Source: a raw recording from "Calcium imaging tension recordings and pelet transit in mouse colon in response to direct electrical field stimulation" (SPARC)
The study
Colons excised from adult mice, flushed and perfused with oxygenated Krebs-Ringer solution at 35 degrees, were stimulated electrically to learn how direct stimulation affects motility. The dataset combines calcium imaging in the middle colon, tension recordings and pellet transit.

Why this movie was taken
It is one of many recordings of nitrergic neurons, cholinergic neurons or interstitial cells of Cajal, and was not chosen for what it shows. Here nitrergic myenteric neurons express the calcium sensor GCaMP6f (nNOS-GCaMP6f; grey, brighter when calcium rises). The proximal colon is stimulated at 20 Hz for 10 s while the middle colon is filmed in widefield, apparently with a 10x objective. One panel, 479 frames, each the mean of 5, so about 0.3 s per frame and about 143 s in all if 0.06 in the file name means seconds per raw frame. Averaging can blur fast signals. The stimulus onset is not stated and the scale is uncertain. One contrast is used throughout (gamma 0.8); movement and bleaching are not corrected, so tissue shifts or focus changes can alter brightness.

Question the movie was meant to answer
Does calcium in nitrergic neurons of the middle colon change when the proximal colon is stimulated and, if so, when and where?

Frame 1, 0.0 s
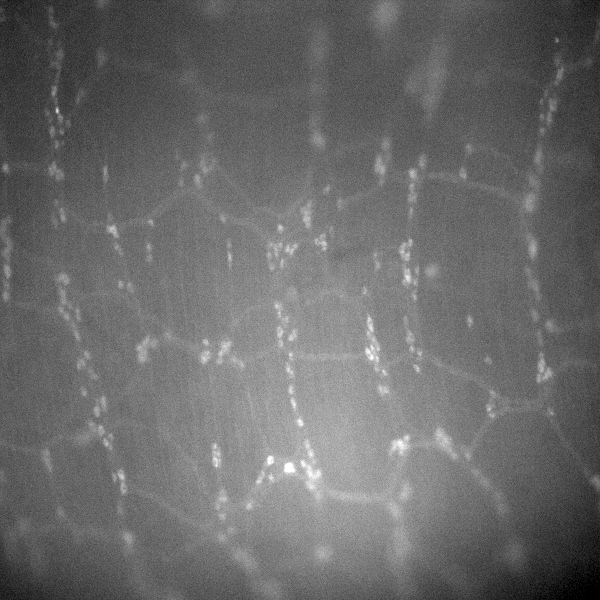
The nitrergic neurons of the myenteric plexus lie between the colon's two muscle layers, their cell bodies gathered in narrow, chain-like ganglia joined by bundles of axons. The faint parallel threads between ganglia are probably fine nitrergic fibres along the circular muscle; if so, the ganglia lie around the gut's circumference and many of the linking bundles run along its length. In other work, most such neurons are inhibitory motor neurons that release nitric oxide and relax the muscle, and a smaller group are descending interneurons. Their tonic output restrains the colon, and their timed activity relaxes the gut ahead of a moving bolus. Action potentials open voltage-gated calcium channels, so GCaMP6f brightens in firing cells. Stimulating the proximal colon tests whether activity reaches these distant neurons through long axons, relays of interneurons, or a contraction that stretches the tissue.

For now the plexus gives only a baseline: most cell bodies are moderately bright and the axon bundles dim. One neuron beside a ganglion, at the bend of a connecting strand, far outshines its neighbours. It may be firing, hold high calcium because it is damaged, or simply express more sensor; one frame cannot separate these. Ganglia toward the edges blur, probably because the tissue is curved, so later brightness changes there need caution.

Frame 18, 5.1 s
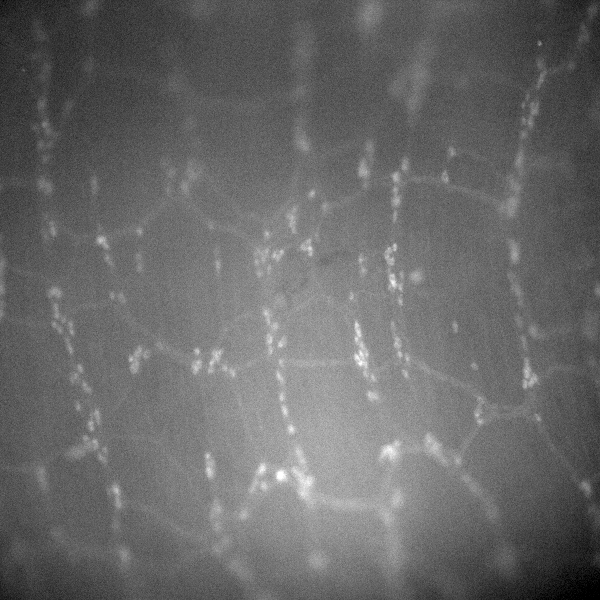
The colon wall is moving, probably because the smooth muscle is active, while its nitrergic neurons show no clear calcium response. The plexus barely shifts for about 2 s, then slides and rotates slightly as a sheet, still moving at 5.1 s. Ganglia in the upper part come only slightly closer together along the presumed long axis, so this is mostly displacement. A contraction outside the field could be pulling this segment; spontaneous activity, relaxation or slippage of the preparation could do the same. Without a stimulus onset, I cannot call it evoked.

The conspicuous neuron looks dimmer, but its neighbours and nearby fine fibres blur too, while some ganglia on the opposite side stay sharp or sharpen. A tilt through focus explains this better than falling calcium. No ganglion brightens as a group and no wave crosses the plexus, so movement has not visibly recruited stretch-sensitive neurons, though brief or weak firing could be missed.

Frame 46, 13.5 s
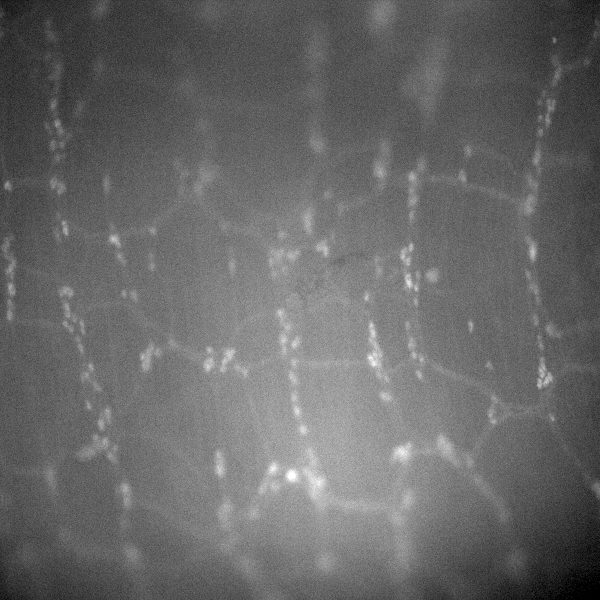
The colon segment reverses its slide and drifts back while the chains near one side also dip and recover rhythmically, and its nitrergic neurons still show no coordinated calcium rise. Along the presumed long axis the plexus travels a little further in its original direction until about 7 s, returns fastest over the next 3 to 4 s, then nearly settles. On one side the ganglia also jerk along the circumference, furthest near 7.5 and 12.6 s, while the opposite chains barely follow. Two beats about 5 s apart suggest small phasic contractions of circular muscle. In other recordings of mouse middle colon, interstitial cells of Cajal and the muscle they pace cycle about 12 times a minute (PMC11937701). Perfusion pulses could mimic this.

The tissue tilts through focus as it moves: neurons in the side chains sharpen while several central ganglia soften and dim, and that opposite pattern argues against calcium signals. The conspicuous neuron stays bright, but it fills the top of the display range, so a steady appearance says little about its calcium. If nitric oxide is aiding relaxation, these cell bodies give no sign of it.

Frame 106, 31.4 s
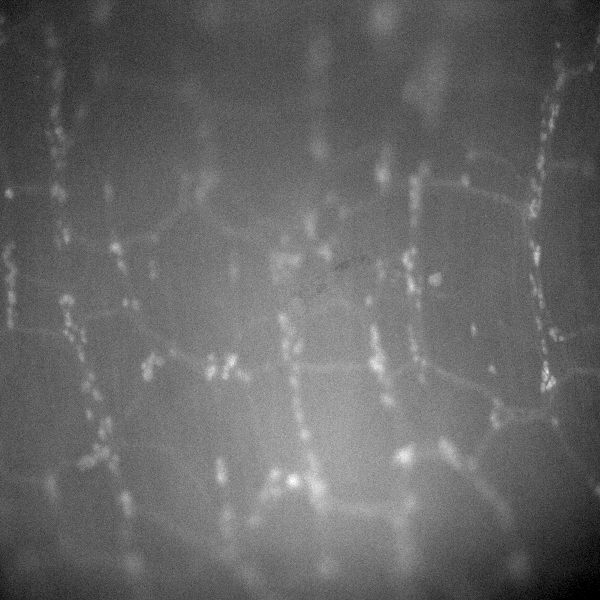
The colon wall keeps beating gently in a regular rhythm while its nitrergic neurons show no convincing calcium response. Ganglia on one side are pulled along the circumference and released about every 5.4 s, furthest near 17.9, 23.3 and 28.7 s, with much smaller movement on the opposite side. Rhythmic circular muscle contraction, paced by interstitial cells of Cajal, probably drives this: in other mouse colon preparations those cells fire about 12 to 15 times a minute (PMC11937701, PMC7806270), close to the 11 a minute here. A pulsing perfusion line is the main alternative.

The plexus also slides back and forth along the presumed long axis, one way until about 18 s, back by about 22 s, and out again by 24 s. Brightness in the cell bodies stays within a few percent of its starting level apart from focus. The central ganglia soften at 31.4 s with almost no sideways movement, so this is a change of depth or focus rather than falling calcium. Any input from the proximal colon has yet to produce a visible group response; sparse or brief firing could still be hidden.

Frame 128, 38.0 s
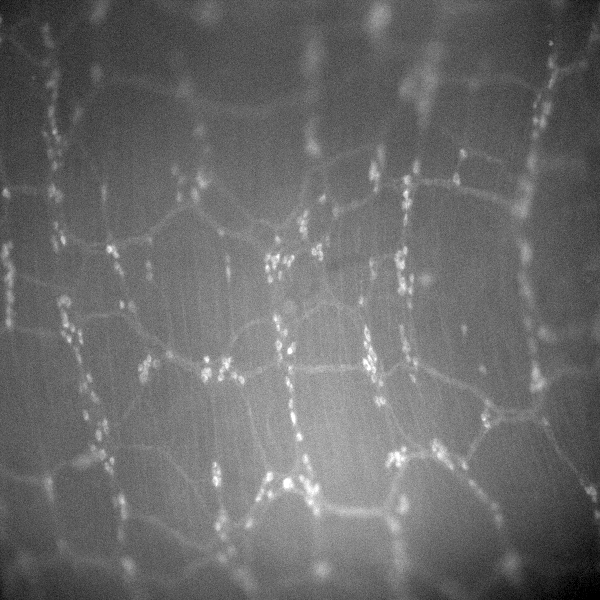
The nitrergic neurons begin to respond: calcium starts rising across the plexus at about 37.4 s, and by 38.0 s the typical cell body is already about 30% above its earlier contrast. Neurons on both sides and in the middle brighten within about a second of one another, together with axon bundles and the fine parallel fibres along the circular muscle, so spikes are probably reaching the axons too. The whole field gains light while the tissue hardly moves and sharpness barely changes, which focus could not do. Three other nitrergic recordings in this dataset brighten at nearly the same point in the file, 36.5 to 37.1 s, so the response is probably locked to the start of stimulation. In related work nearly all nitrergic neurons of the middle colon responded to proximal stimulation (PMC11937701).

Earlier, between 31.4 and 32.6 s, central neurons only came into focus: they resolved with almost no sideways movement and no gain in total light, as after refocusing or a movement in depth. The rhythmic side contraction near 34 s is already weaker than those before it.

Many central neurons appear as rings, as expected when GCaMP6f stays out of the nucleus. The conspicuous neuron is too bright for the display to show whether its nucleus is dark.

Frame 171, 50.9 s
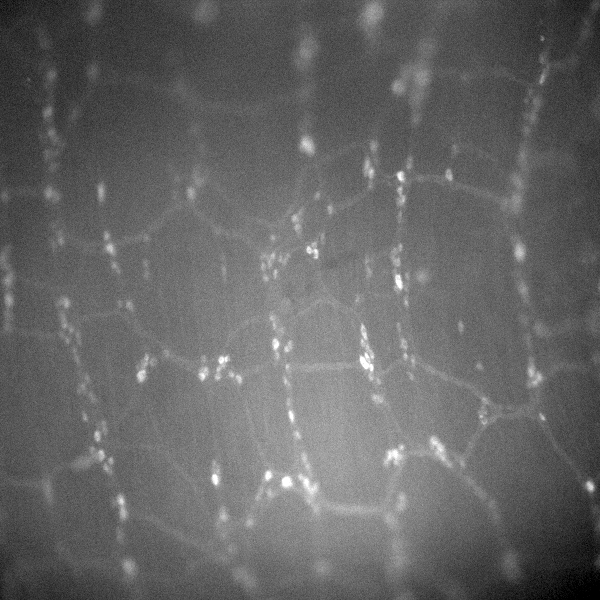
The nitrergic plexus reaches its full response and then lets go. Median contrast peaks about 1.6 to 1.7 times the earlier level near 40 to 41 s, and about 85% of the tracked cell bodies and bundle sites exceed 1.2 times. Most start within a second of each other with no consistent gradient across the field, so no direction of spread is resolved. Synaptic drive through long descending axons or interneuron relays probably makes these neurons fire. The signal sags to about 1.4 by 48 to 49 s, then falls steeply to about 1.1 by 50.9 s. The field loses light as it falls, so although the wall is starting to shift, falling calcium probably accounts for much of the drop. Other recordings in the dataset also fall at about 49 to 50 s, so the train very likely ends here. A 10 s train spanning 12.5 s on this clock suggests that the labelled times run about a quarter long.

The response is uneven: a minority rise late, after 42 to 44 s, and stay high as neighbours return to baseline. The rhythmic side contractions flatten almost completely while the plexus is active. That fits nitrergic inhibition of muscle and interstitial cells, as in tonic inhibition (PMC6416298), although they were weakening before.

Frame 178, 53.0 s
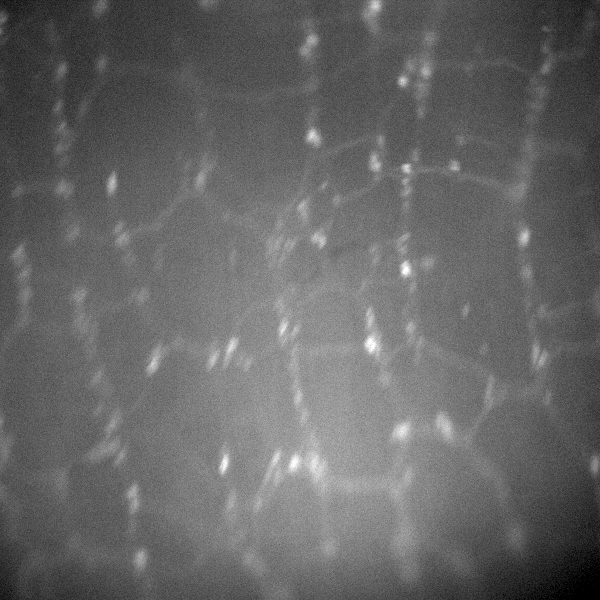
The colon wall now makes the fastest, largest movement so far, probably a muscle contraction, beginning 2 to 3 s after the broad nitrergic signal collapsed. The plexus drifts slowly until 52.4 s, then lurches by 53.0 s, fast enough to streak many central cell bodies. Ganglia already draw about 4% closer around the presumed circumference and only about 1% along the long axis, so circular muscle probably leads; tilt or retreat from the objective could contribute. Upper ganglia sharpen while lower and central ones blur, so their brightness changes there cannot be read as calcium.

Most neurons are back near their pre-response level. A few behave differently: before the lurch, while still sharp and nearly still, one or two cells in an off-centre chain brighten further, from about 1.5 to 1.7 times baseline to 2 or more.

The contraction starts about 15 s after the calcium rise. In related work, contractions after proximal stimulation began 16 ± 6 s after stimulus onset, and many nitrergic neurons fell silent just before contractions while others switched on (PMC11937701). Release from nitrergic inhibition, a propagating contraction and excitatory drive could all contribute.

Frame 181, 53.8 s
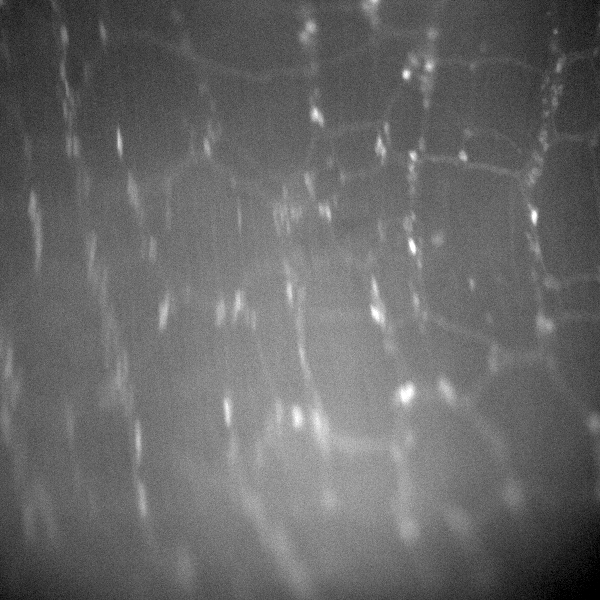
The circular muscle is now probably contracting hard. Ganglia draw about 6 to 9% closer along the presumed circumference, while their spacing along the long axis hardly changes. The wall first moves obliquely, then almost purely around the circumference, and it is still accelerating at 53.8 s. Lower ganglia travel several times farther than some upper ones, and the side chain farthest from the upper group moves most, so the pull is uneven, as a contraction stronger in or beside one part of the segment would produce. Rolling of the gut could foreshorten the same axis and would help explain the blurred lower plexus.

The selected neurons remain bright, but no new calcium wave appears. Apparent elongation of cell bodies is mostly motion during each averaged frame, not stretching. If those neurons still release nitric oxide, it is not enough to prevent this contraction, and most other nitrergic neurons had already returned to baseline before it.

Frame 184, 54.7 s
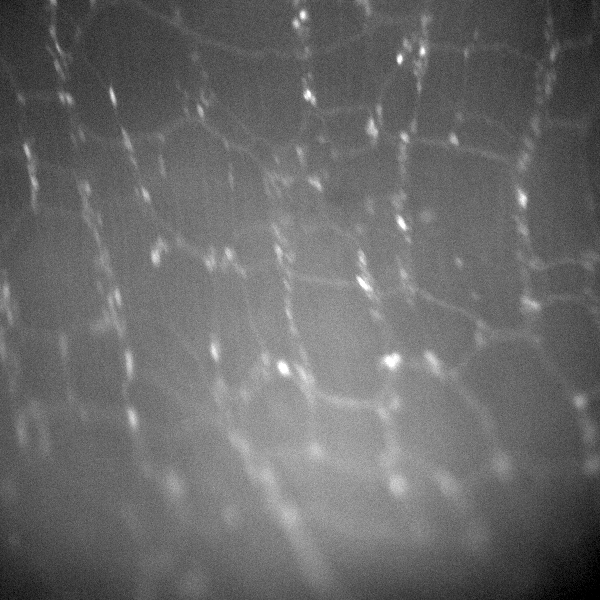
The circular muscle is still shortening, but this contraction is past its fastest phase: ganglia slow steadily from 53.8 to 54.7 s, and the streaked cell bodies become compact again, confirming that their elongation was motion. Ganglia in the central and fastest-moving side chains draw roughly another 7 to 10% closer around the circumference, against only about 2% in the chains on the opposite side. Long-axis spacing changes by about 1%. A rigid roll should foreshorten both sides similarly, so this gradient favours a local contraction strongest toward one end of the segment, though twisting could add to it. Oral and anal ends are not marked, so the gradient gives no direction of propagation.

The axon bundles linking the chains reappear as motion and defocus lessen, so this is not renewed firing. The nitrergic neurons now divide sharply: most cells that can be tracked sit at or below their level before the response, while a minority stand at twice that or more, including one or two cells in upper ganglia beside dim neighbours at the same focus. That pattern fits a subset firing during the contraction while the majority is quiet.

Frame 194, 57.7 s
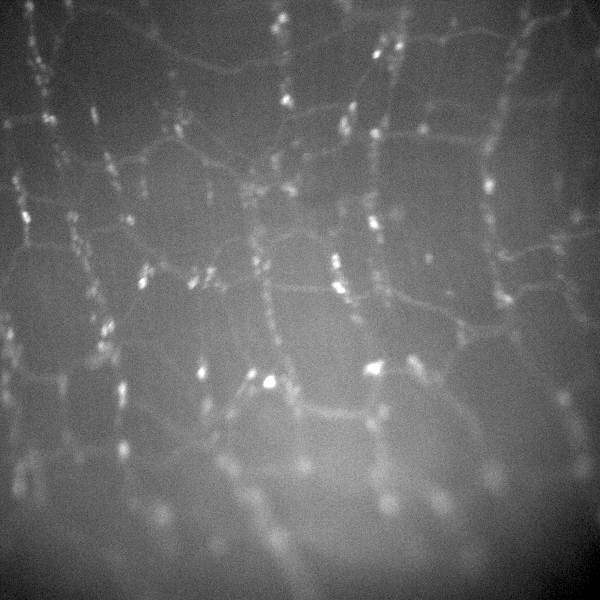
The circular muscle contraction peaks and begins to let go, but not everywhere at once. In the chains on the side that had shortened least, ganglia draw about 5 to 7% apart around the circumference by 55.3 to 55.6 s. The opposite, strongly contracted side shortens about 5% more, holds until about 56.2 s, then re-lengthens by roughly 10%, fastest after 57 s. Such staggered relaxation would fit a contraction moving along the colon, though twisting or unequal strength could mimic it. Upper and middle chains come about 4% closer along the long axis, mostly before 56.2 s, perhaps from longitudinal muscle shortening or tilt.

Several nitrergic neurons brighten anew during this phase. Between about 55.5 and 57 s a cell near the top of one central chain changes from a ring to a filled bright body while its neighbours stay dim, and a small neuron beside the conspicuous one brightens by 58 s. There is no group-wide rise. These cells resemble the nitrergic 'on' neurons that switch on just after contraction onset in related work, while about half fall silent (PMC11937701). Their nitric oxide could assist relaxation, but fading excitation or elastic recoil could explain it too.

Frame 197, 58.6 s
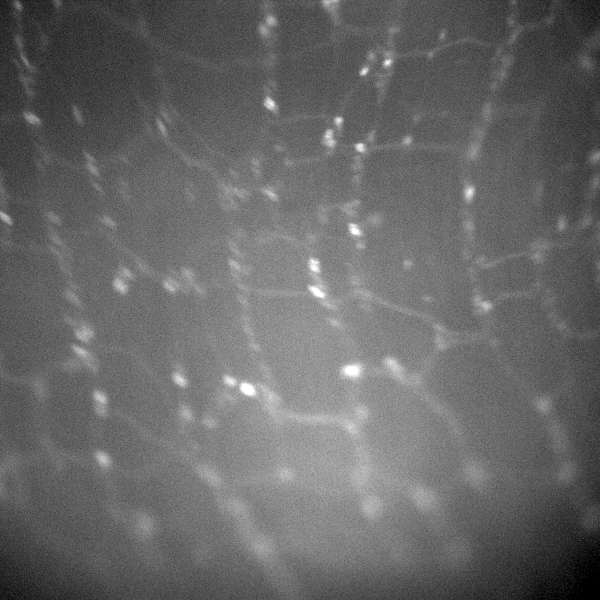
The circular muscle is relaxing unevenly as the whole segment is pulled along the gut's presumed long axis. The strip that contracted hardest probably accounts for the side chains whose ganglia draw about another 3% apart around the circumference. A group of ganglia in the upper, off-centre chains instead comes about 5% closer to those below, mostly before 58.3 s. This fits a small local shortening while neighbouring muscle lets go, although tilt or twisting could mimic it.

The slide along the long axis then gathers speed. Most chains travel together and their spacing scarcely changes, so longitudinal muscle within this field is probably not shortening much; muscle outside the field, or recoil of the preparation, could be pulling it.

The selected neurons remain bright, and no rise spreads through their ganglia. Oblique streaking by 58.6 s explains why some cell bodies look dimmer and the fine fibres fade, so neither calcium decay nor a fresh inhibitory volley can be inferred.

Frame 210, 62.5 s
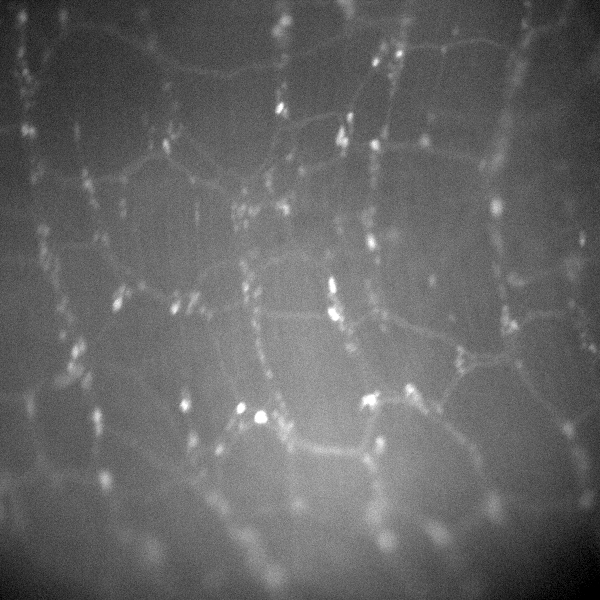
The colon muscle now relaxes along both axes, first lengthwise and then around the circumference. The slide stalls by about 59.2 to 59.8 s and reverses. Chains spread about 6 to 8% apart along the presumed long axis, mostly by 60.4 s, as if longitudinal muscle releases or a neighbouring pull eases. After 60.4 s ganglia separate around the circumference, by roughly 12 to 14% in the off-centre chains whose upper ganglia had just drawn in, but only about 2 to 5% in the outer chains. That staggered, uneven re-lengthening fits relaxing circular muscle better than a rigid slide, although untilting could contribute.

A minority of nitrergic neurons is strongly active through this relaxation. About 15% of the tracked sites exceed 1.5 times their pre-response contrast, while the typical neuron sits slightly below its own baseline. Some of the bright cells had returned almost to baseline before the contraction, so this is a renewed calcium rise in selected cells rather than slow clearance from the first response. Nitric oxide from these few could be helping the muscle lengthen, and fading excitation and elastic recoil could also do so.

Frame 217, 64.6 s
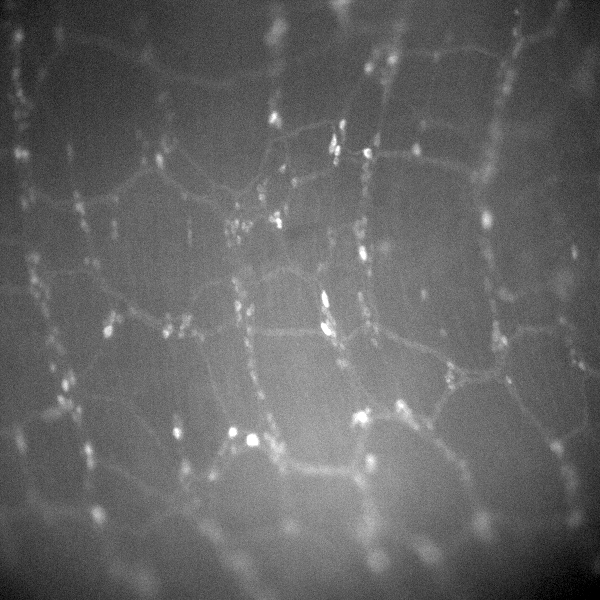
The circular muscle is still letting go, more slowly and with the tail of the relaxation now nearly spent. Ganglia separate about another 3 to 4% around the circumference in the central chains and in those on the conspicuous neuron's side, but only about 1 to 1.5% in the opposite outer chains. Spacing along the long axis changes by less than 1%, so this is no longer the two-axis release seen just before. The tissue moves fastest until about 63.4 s and has almost stopped by 64.6 s, as expected if fading muscle tone and elastic recoil are approaching a resting length. Residual untilting could contribute.

The fine fibres and small cell bodies in the middle resolve as some upper ganglia soften, so their opposite brightness changes reflect focus. The selected neurons remain bright and their neighbours show no shared rise. The plexus thus gives no sign of a fresh nitrergic volley driving this late relaxation, although steady firing by the bright cells would not show.

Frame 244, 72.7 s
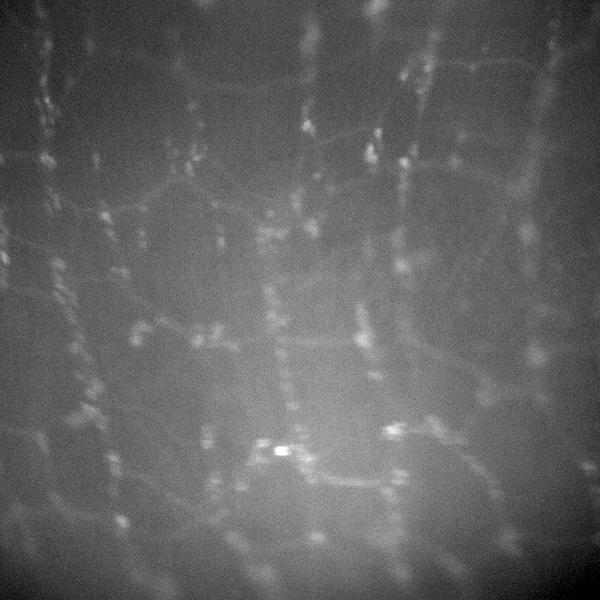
The selected nitrergic neurons switch off together while the colon wall rests, and then the wall starts a second fast movement. From about 66 to 71 s their contrast falls from roughly 1.8 to 1.3 times baseline, whereas other neurons at the same focus slip only from about 1.0 to 0.9. The tissue is nearly still for most of this time, so the fall is mostly calcium. A cell near the top of one central chain that had looked filled shows a ring again. Firing therefore outlasted the first contraction and ended over several seconds, which excludes a fixed high resting signal for most of these cells. Related work describes nitrergic neurons whose 'on' response lasts through a contraction (PMC11937701).

Between 71.2 and 72.7 s the plexus shifts mainly along the presumed long axis and is still moving, since cell bodies streak that way. Ganglia on the leading side travel farthest, while circumferential spacing changes little. This segment is therefore probably being pulled lengthwise, perhaps by contraction outside the field, rather than shortening itself; tilt could contribute. No new calcium rise precedes it, and the broader dimming at 72.7 s is motion and defocus.

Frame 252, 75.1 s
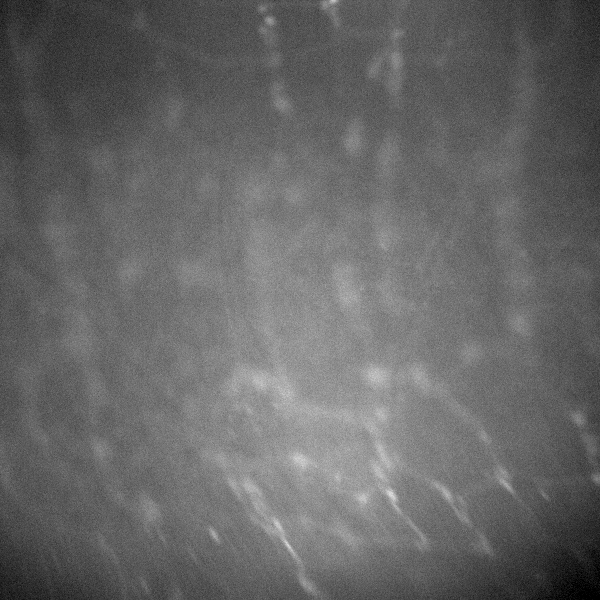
The circular muscle is now probably contracting hard again, so this second event has grown beyond the lengthwise pull first seen. The plexus pauses near 73.0 s, long enough for cell bodies to become compact. By 73.6 s the central wall has bowed out of focus while ganglia toward both ends of the chains stay sharper. Shortening follows: between 73.9 and 75.1 s the lower ganglia travel much farther than the upper ones, so their separation around the circumference falls by roughly 11 to 15%. Long-axis motion reverses, with only small spacing changes in the central chains. Lower ganglia streak obliquely, suggesting fast shear or twisting; rolling or tilt may exaggerate the shortening.

At 73.0 s the conspicuous neuron is the only cell that clearly outshines the rest; the others that were bright through the first contraction no longer stand out. No group rise precedes this contraction, so a nitrergic volley does not visibly trigger it. Later fading is defocus, so nitrergic calcium cannot then be judged. A second contraction about 20 s after the first suggests either a separate event or another phase of one longer motor complex.

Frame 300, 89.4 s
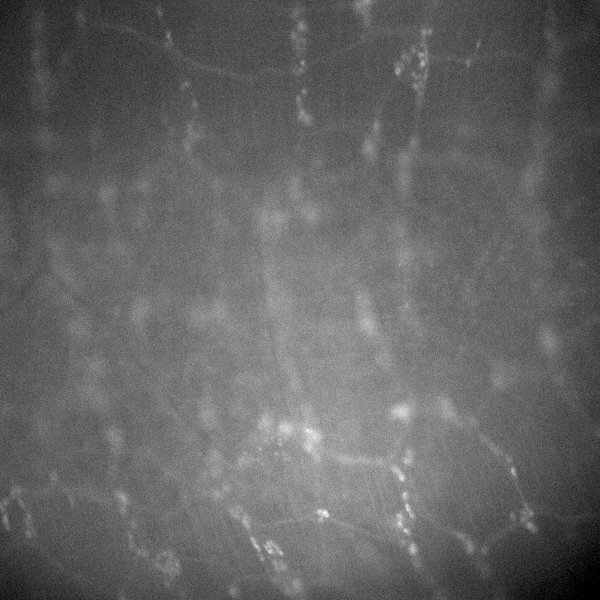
The circular muscle finishes its second contraction, then relaxes for about 10 s in rhythmic steps, without a visible coordinated calcium rise in the nitrergic neurons. Central ganglia draw roughly another 6 to 9% closer around the circumference and are tightest near 79 s, while oblique streaking shows that the lower wall is still moving fast. They then separate by roughly 20 to 24% by 89.4 s, quickest just after the peak. Superimposed on this, side chains are pulled furthest near 76.9, 81.7 and 87.1 s, about every 5 s. That interval matches the interstitial-cell rhythm known in mouse colon (PMC11937701), so phasic muscle contractions probably ride on the slow relaxation.

Central neurons sharpen near 79.9 and 84.7 s, blur at 87.1 s and partly recover, in step with this rhythm rather than with firing. At 84.7 s, when its neighbours are well resolved, the conspicuous neuron only slightly outshines them, and at 89.4 s it is lost in the blurred centre. It may lie at another depth or its calcium may have fallen; either way, this interval gives no evidence of sustained firing. Fading excitation and elastic recoil could explain the relaxation.

